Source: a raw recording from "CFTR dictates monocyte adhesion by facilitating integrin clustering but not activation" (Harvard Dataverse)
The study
The authors ask how CFTR, the channel mutated in cystic fibrosis, affects monocyte adhesion and the integrins involved. The flow-chamber recordings cover three experiment days, with or without the chemokine CCL2 and with 0, 10 or 50 µM CFTR inhibitor.

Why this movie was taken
It is one of many fields recorded to compare these conditions, here no CCL2 (inferred from the folder label NA) and no inhibitor, on 2022-09-08. 'Adherence' names the assay, not the behaviour of each cell. The cells are monocytes of unrecorded source; the paper describes a coating of P-selectin and ICAM-1. Greyscale is transmitted light with DIC-like relief; nothing is fluorescently labelled, so integrins cannot be seen. Flow runs right to left (inferred from motion); shear stress and time since flow began are unknown. The dark band at the top appears to be the channel wall. Single view, 512 x 512 px, about 0.97 µm per pixel (inferred). All 30 raw frames, 0.1 s apart (inferred), 0 to 2.9 s, without registration or shading correction. No addition during the movie is recorded. The short duration limits what can be said about lasting adhesion.

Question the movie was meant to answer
How do monocytes in this field behave under flow without CCL2 or CFTR inhibitor: which, if any, move, how fast, and which stay in place?

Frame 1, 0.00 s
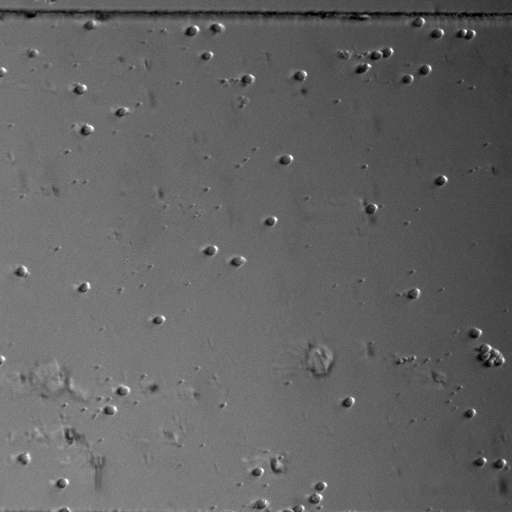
Monocytes here lie on a coated chamber floor that stands in for inflamed vessel wall, while flow pulls on them. From other work, PSGL-1 on monocyte microvilli binds P-selectin through bonds that form and break quickly, so a captured cell can roll. Firm arrest needs β2 integrins, LFA-1 and Mac-1, to hold ICAM-1. CCL2, acting through CCR2, normally speeds this by switching integrins to high affinity from inside the cell. With no CCL2 and CFTR uninhibited, this field tests how much holding comes from selectin bonds, basal integrin activity and any signalling from PSGL-1 itself.

A few dozen monocytes, roughly 12 µm across, are at the surface. Most are single and compact, with crisp outlines that place them near the floor, as expected of rolling or newly arrested cells rather than fully spread ones. Several have a faint pale fringe on the presumed downstream side, possibly a thin membrane flap, though relief optics could contribute. A few cells touch, and one tight cluster may be held by cell-cell contacts. The much smaller bodies are probably platelets or fragments.

One frame cannot separate rolling from arrest; displacement along the flow in the coming frames will.

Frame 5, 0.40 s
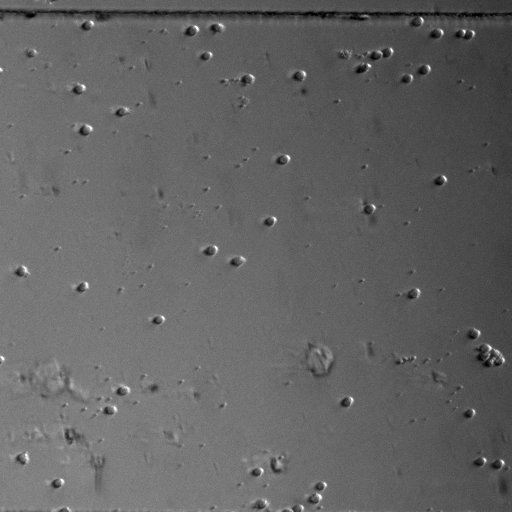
The monocytes split into two behaviours under the same flow: many hold position, while others creep downstream, as expected if selectin bonds slow some cells and firmer links stop others. The fastest, far from the channel wall, advances about 4 µm in 0.4 s (roughly 11 µm/s), but nearly 3 µm of that comes in a single 0.1 s step (near 30 µm/s), with slower travel on either side. That looks like a brief slip between bonds. Several others cover 2–3 µm (about 5–7 µm/s), and a further group shifts by only about 1 µm. The internal relief of one mover changes as it advances, which fits turning over while rolling but does not prove it.

A faint streak crosses the edge of the field between 0.2 and 0.3 s, probably an unattached cell or fragment carried at about 2–3 mm/s. The creepers travel hundreds of times slower, so something is braking them, most likely repeated PSGL-1–P-selectin bonding and release. The tight cluster and about a dozen single cells show no clear displacement. Without CCL2, basal β2-integrin–ICAM-1 binding, perhaps helped by PSGL-1 signalling, could hold them, but 0.4 s cannot separate firm arrest from a pause between rolling steps.

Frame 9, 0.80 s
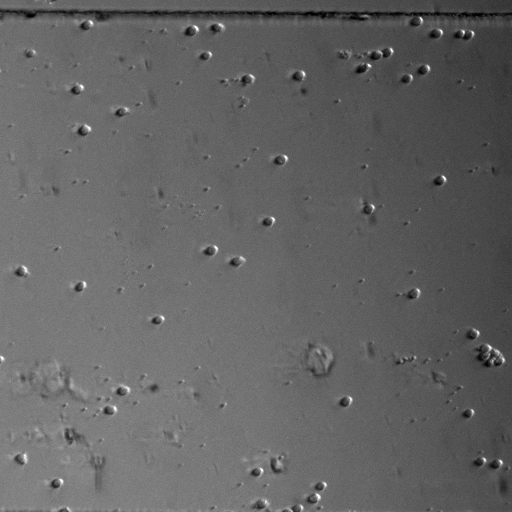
The two behaviours persist, so the same monocytes that held for the first 0.4 s are still resisting flow while the creeping group continues downstream. The quickest cells I can follow, including one near mid-field and two toward the downstream edge, cover roughly 2 µm (about 5–6 µm/s), mostly in small successive steps rather than one jump. Other movers advance about 1 µm. That gradual travel suits several P-selectin–PSGL-1 bonds sharing the load, with rear bonds releasing as new ones form ahead, though no bond or tether is resolved.

The cell that slipped at about 0.2 s now covers only about 1 µm (roughly 2 µm/s), so it has regained its brake.

Of two neighbouring monocytes near mid-field, the downstream one stays fixed while its upstream partner creeps about 0.5 µm (near 1 µm/s); the tight cluster also stays fixed. Similar cells under presumably similar flow thus differ in their grip, perhaps in basal LFA-1 or Mac-1 activity or in local ligand density. A hold of 0.8 s strengthens, but does not prove, firm arrest.

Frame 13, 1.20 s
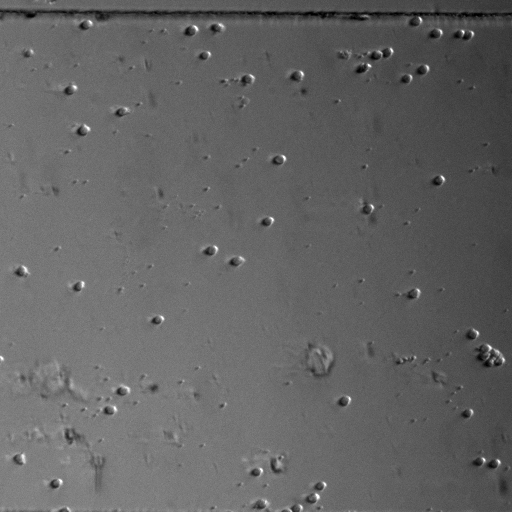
One monocyte toward the downstream edge partly loses its grip and slips. It moves about 1.2 µm per 0.1 s at first, then roughly 2.5 µm in the last step, for a total of about 6 µm (mean about 16 µm/s, with a final burst near 25). Its surface relief changes as it advances, consistent with turning. The acceleration probably means that rear P-selectin–PSGL-1 bonds failed faster than new ones formed ahead, shifting load onto the remainder; a local gap in ligand could do the same. In neutrophils on P-selectin, breaking a single membrane tether is enough to make the cell jump forward (PMC4928115). This is the second brief slip within otherwise slow rolling.

Other rollers keep to about 1–2 µm per 0.4 s, so the slip is local to that cell rather than a flow surge. Between 1.0 and 1.1 s a blurred streak about one cell wide sweeps across mid-field in the flow direction at roughly 3 mm/s or more, an unattached cell passing without capture. The downstream member of the mid-field pair, almost beneath part of that path, does not stir, nor does the tight cluster; the pair's upstream partner again creeps about 0.5 µm. Holding to 1.2 s makes firm adhesion more plausible, though basal integrin binding remains inferred.

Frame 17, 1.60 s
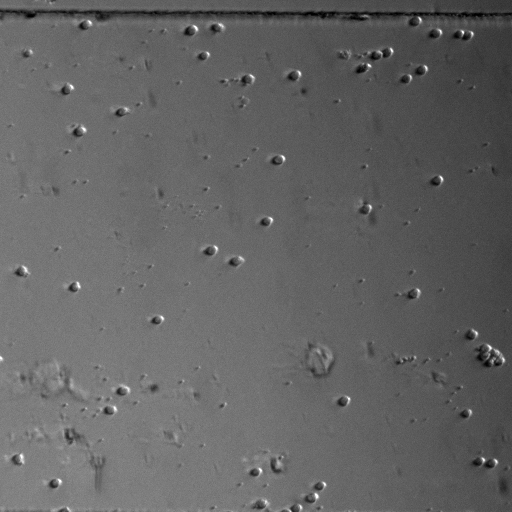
Rolling monocytes advance unevenly, each on its own schedule, as expected when a small, changing set of P-selectin–PSGL-1 bonds carries the load. Three cells toward the downstream edge each cover about 3–4 µm in 0.4 s (roughly 8–10 µm/s). Two make most of that advance early and then slow, whereas the third barely moves at first and speeds up toward the end, with about 2 µm in its last step. This lack of synchrony argues against a flow pulse and for local bond loss and replacement. One of the early movers looks smeared at 1.3 s, as a jump within one exposure would produce, and then shows its highlight at a new angle, consistent with turning. No cell I can follow exceeds about 20 µm/s, so rollers remain braked.

Near the upstream edge, one monocyte moves about 2 µm while its downstream neighbour shifts by about 0.6 µm, so the gap narrows to about one cell diameter between centres and they may be about to touch.

The tight cluster and about a dozen single cells, including the downstream member of the mid-field pair, still hold at 1.6 s; its upstream partner keeps creeping at about 1 µm/s. Their grip outlasts several rolling steps by other cells, which favours basal integrin support, though long selectin-mediated pauses remain possible.

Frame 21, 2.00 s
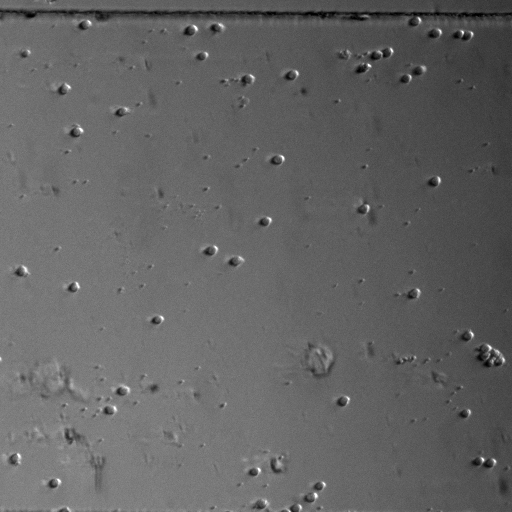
The monocyte beside the tight cluster loosens its grip and then brakes again. It moves about 4 µm downstream (mean about 10 µm/s), with roughly 2.7 µm of that by 1.8 s, another 0.9 µm by 1.9 s and only about 0.2 µm in the last step. It also drifts about 1 µm sideways, as might happen if the surviving bonds pull off-centre. The slowdown suggests that fresh P-selectin–PSGL-1 bonds, perhaps with transient integrin help, took up the load. The adjacent cluster does not move, so the difference probably lies in attachment rather than local flow.

Three rollers near the downstream edge cover about 3 µm each (7–8 µm/s), and several others about 2 µm. The two neighbours near the upstream edge now appear to abut, and the follower slows to about 1 µm in 0.4 s while the one ahead moves slightly less.

From 1.9 to 2.0 s another unattached cell streaks past on the channel-wall side at more than 2 mm/s, and none of the bound cells is swept away with it. The cluster and about a dozen single cells, including the downstream member of the mid-field pair, hold at 2.0 s. Without added CCL2, this persistence further favours basal integrin support, although brief recording cannot establish lasting arrest.

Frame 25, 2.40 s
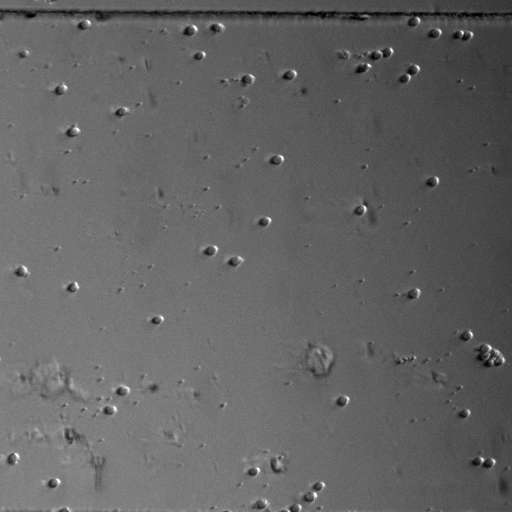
A monocyte near the upstream edge, on the channel-wall side, loosens, lurches about 3 µm downstream in the first 0.1 s (near 30 µm/s), then brakes beside a slower neighbour. It covers about 5 µm in all, but under 0.5 µm per 0.1 s at the end, while the neighbour shifts about 1 µm. The two touch from about 2.1 s. New P-selectin–PSGL-1 bonds may have stopped it, or the neighbour may be blocking it. The lurch follows closely on the unattached cell that passed roughly one cell diameter to its side; a second roller under that path also steps 1.4 µm at 2.1 s. A glancing disturbance may thus have helped break bonds, but chance is possible and holding cells did not respond.

Upstream of mid-field, another roller advances about 3 µm and slightly sideways, uncovering a small dark spot that stays put. The spot was already beside the cell at 0 s and has not moved, so it is a fixed surface body rather than membrane pulled from the cell.

The cell beside the tight cluster now moves less than 1 µm, so its earlier braking lasted. Other rollers toward the downstream edge cover 2–3 µm. The downstream member of the mid-field pair, the cluster and about a dozen single cells still hold at 2.4 s, strengthening the case for firm adhesion without added CCL2.

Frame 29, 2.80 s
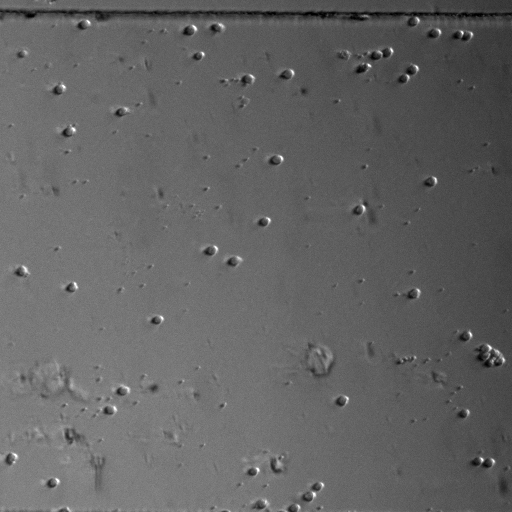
A monocyte toward the downstream edge briefly loses its brake and recovers it. It advances about 4 µm (mean about 10 µm/s), with roughly 2.5 µm in the first 0.1 s and only about 0.3–0.6 µm per step after that. The small body that now appears behind its flank is not a trailing projection: it lay just ahead of the cell at 0 s, stays in place, and the cell has simply moved past it. Sudden bond loss followed by fresh P-selectin–PSGL-1 binding would explain the slip, though no bonds are visible.

Other rollers cover about 1–3 µm. The pair that met on the channel-wall side near the upstream edge now advances together by about 1 µm, with the front cell moving faster than before contact, as if pushed or loaded by the one behind. The cell beside the fixed dark spot shifts another 1 µm.

From 2.4 to 2.6 s an unattached cell streaks through at about 2.6 mm/s without being caught. In the mid-field pair, the downstream monocyte holds while its upstream partner speeds up slightly, creeping about 1 µm. The tight cluster and about a dozen single cells still hold at 2.8 s. Without added CCL2, rolling and holding therefore coexist; basal integrin support is plausible but unproven.

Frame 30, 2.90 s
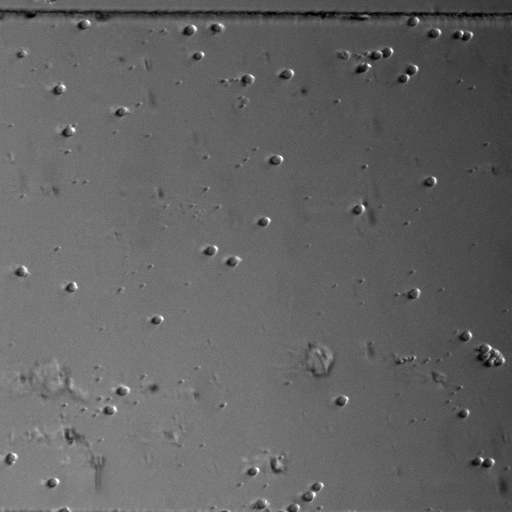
The monocytes keep the same mix of creeping and holding in this last 0.1 s step, and none makes a clear burst. The largest shift I can follow is the upstream partner of the mid-field pair, which slides a little under 1 µm while its neighbour holds. It had crept at roughly 1 µm/s since the start, so it probably works through a few P-selectin–PSGL-1 bonds, one of which may now have given way. The cell beside the fixed dark spot and a few other rollers move about 0.4 µm. The tight cluster and several single cells show no shift.

Across 2.9 s, then, monocytes without added CCL2 and with CFTR uninhibited either creep or stay put. Most creepers average about 1–5 µm/s (median near 2), reach 5–10 µm/s only in their faster intervals, and slip briefly at 20–30 µm/s. Selectin bonds fit the rolling. Basal LFA-1 or Mac-1 binding could explain the holding, but the movie shows neither integrin state nor any effect of CFTR, and is too short to prove lasting arrest.

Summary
Flow pushes each monocyte along a P-selectin/ICAM-1 floor, and adhesion opposes it. From other work, short-lived PSGL-1–P-selectin bonds allow rolling, whereas β2 integrins on ICAM-1 give firm arrest; CCL2 switches those integrins on in monocytes (PMC13685610), but PSGL-1 binding alone can also raise β2-integrin adhesion in other leukocytes (PMC3849276), locally within a second in neutrophils (PMC9692129). Without added CCL2, this field shows a range from holding to slow creep. From 0 to 2.9 s, about a dozen monocytes outside the tight cluster, and the cluster itself, do not visibly move, while about thirty others creep downstream. The creepers advance unevenly. Brief slips of 2–3 µm in 0.1 s strike different cells at about 0.2, 1.2, 1.6, 2.1 and 2.5 s, and one beside the cluster loosens and brakes by 2.0 s. Because these slips are not synchronous, local bond turnover is likelier than a flow surge. Meanwhile several unattached cells, or in the faintest cases perhaps fragments, streak through at roughly 2–3 mm/s (near 0.2, 1.0, 1.9 and 2.5 s, with a fainter one near 2.0 s). None is captured, and apart from losses at the downstream edge I see no bound monocyte released.

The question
The movie answers this partly. Comparing 0.00 with 2.90 s, most movers travel about 2–13 µm, averaging 1–5 µm/s (median near 2); the fastest, toward the downstream edge, travels about 20 µm (7 µm/s). Brief slips reach 20–30 µm/s. All are hundreds of times slower than the unattached cells, so even the fastest creepers are held back by adhesion. About a dozen cells, including the downstream member of the mid-field pair, plus the tight cluster, hold within measurement error throughout; the upstream member creeps from the start. Rolling by rotation is likely but unproven, and 2.9 s cannot establish lasting arrest. Three other no-CCL2 fields of the same day show a similar mix, with roughly three to five in ten tracked cells moving under 1 µm, against about nine in ten in one far more crowded CCL2 field. That fits CCL2-driven arrest, but one field cannot establish it, and none of this shows what CFTR does.

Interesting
1. Mobile monocytes within about 20 µm of the channel wall creep at roughly 1–2 µm/s, against a median near 3 µm/s for movers farther away (six against twenty-four cells). Three other no-CCL2 fields show similarly slow cells beside their walls. Shear may be lower there. I am fairly sure of the difference but not its cause. Test: map flow with beads and plot speed against wall distance across fields.

2. Two rollers catch slower downstream neighbours near the upstream edge (by about 2.0 and 2.1 s), and the pairs stay in apparent contact. One catching cell falls from about 5 to 2 µm/s; in the other pair the caught cell speeds up from about 1 to 2.5 µm/s. Contact could brake the cell behind and load the bonds of the one ahead, or add PSGL-1–L-selectin binding. The contact is clear; the mechanism is a guess. Test: block L-selectin and compare speeds before and after contact.

3. Rollers near the path of an unattached cell tend to take unusually large steps as it passes, including the lurch at 2.1 s, while holding cells do not react. A passing cell might strike rollers or disturb flow enough to break a few bonds. I have low confidence: only eight cell–passage pairs, noticed after the fact. Test: vary the density of free cells and count slips against passages.

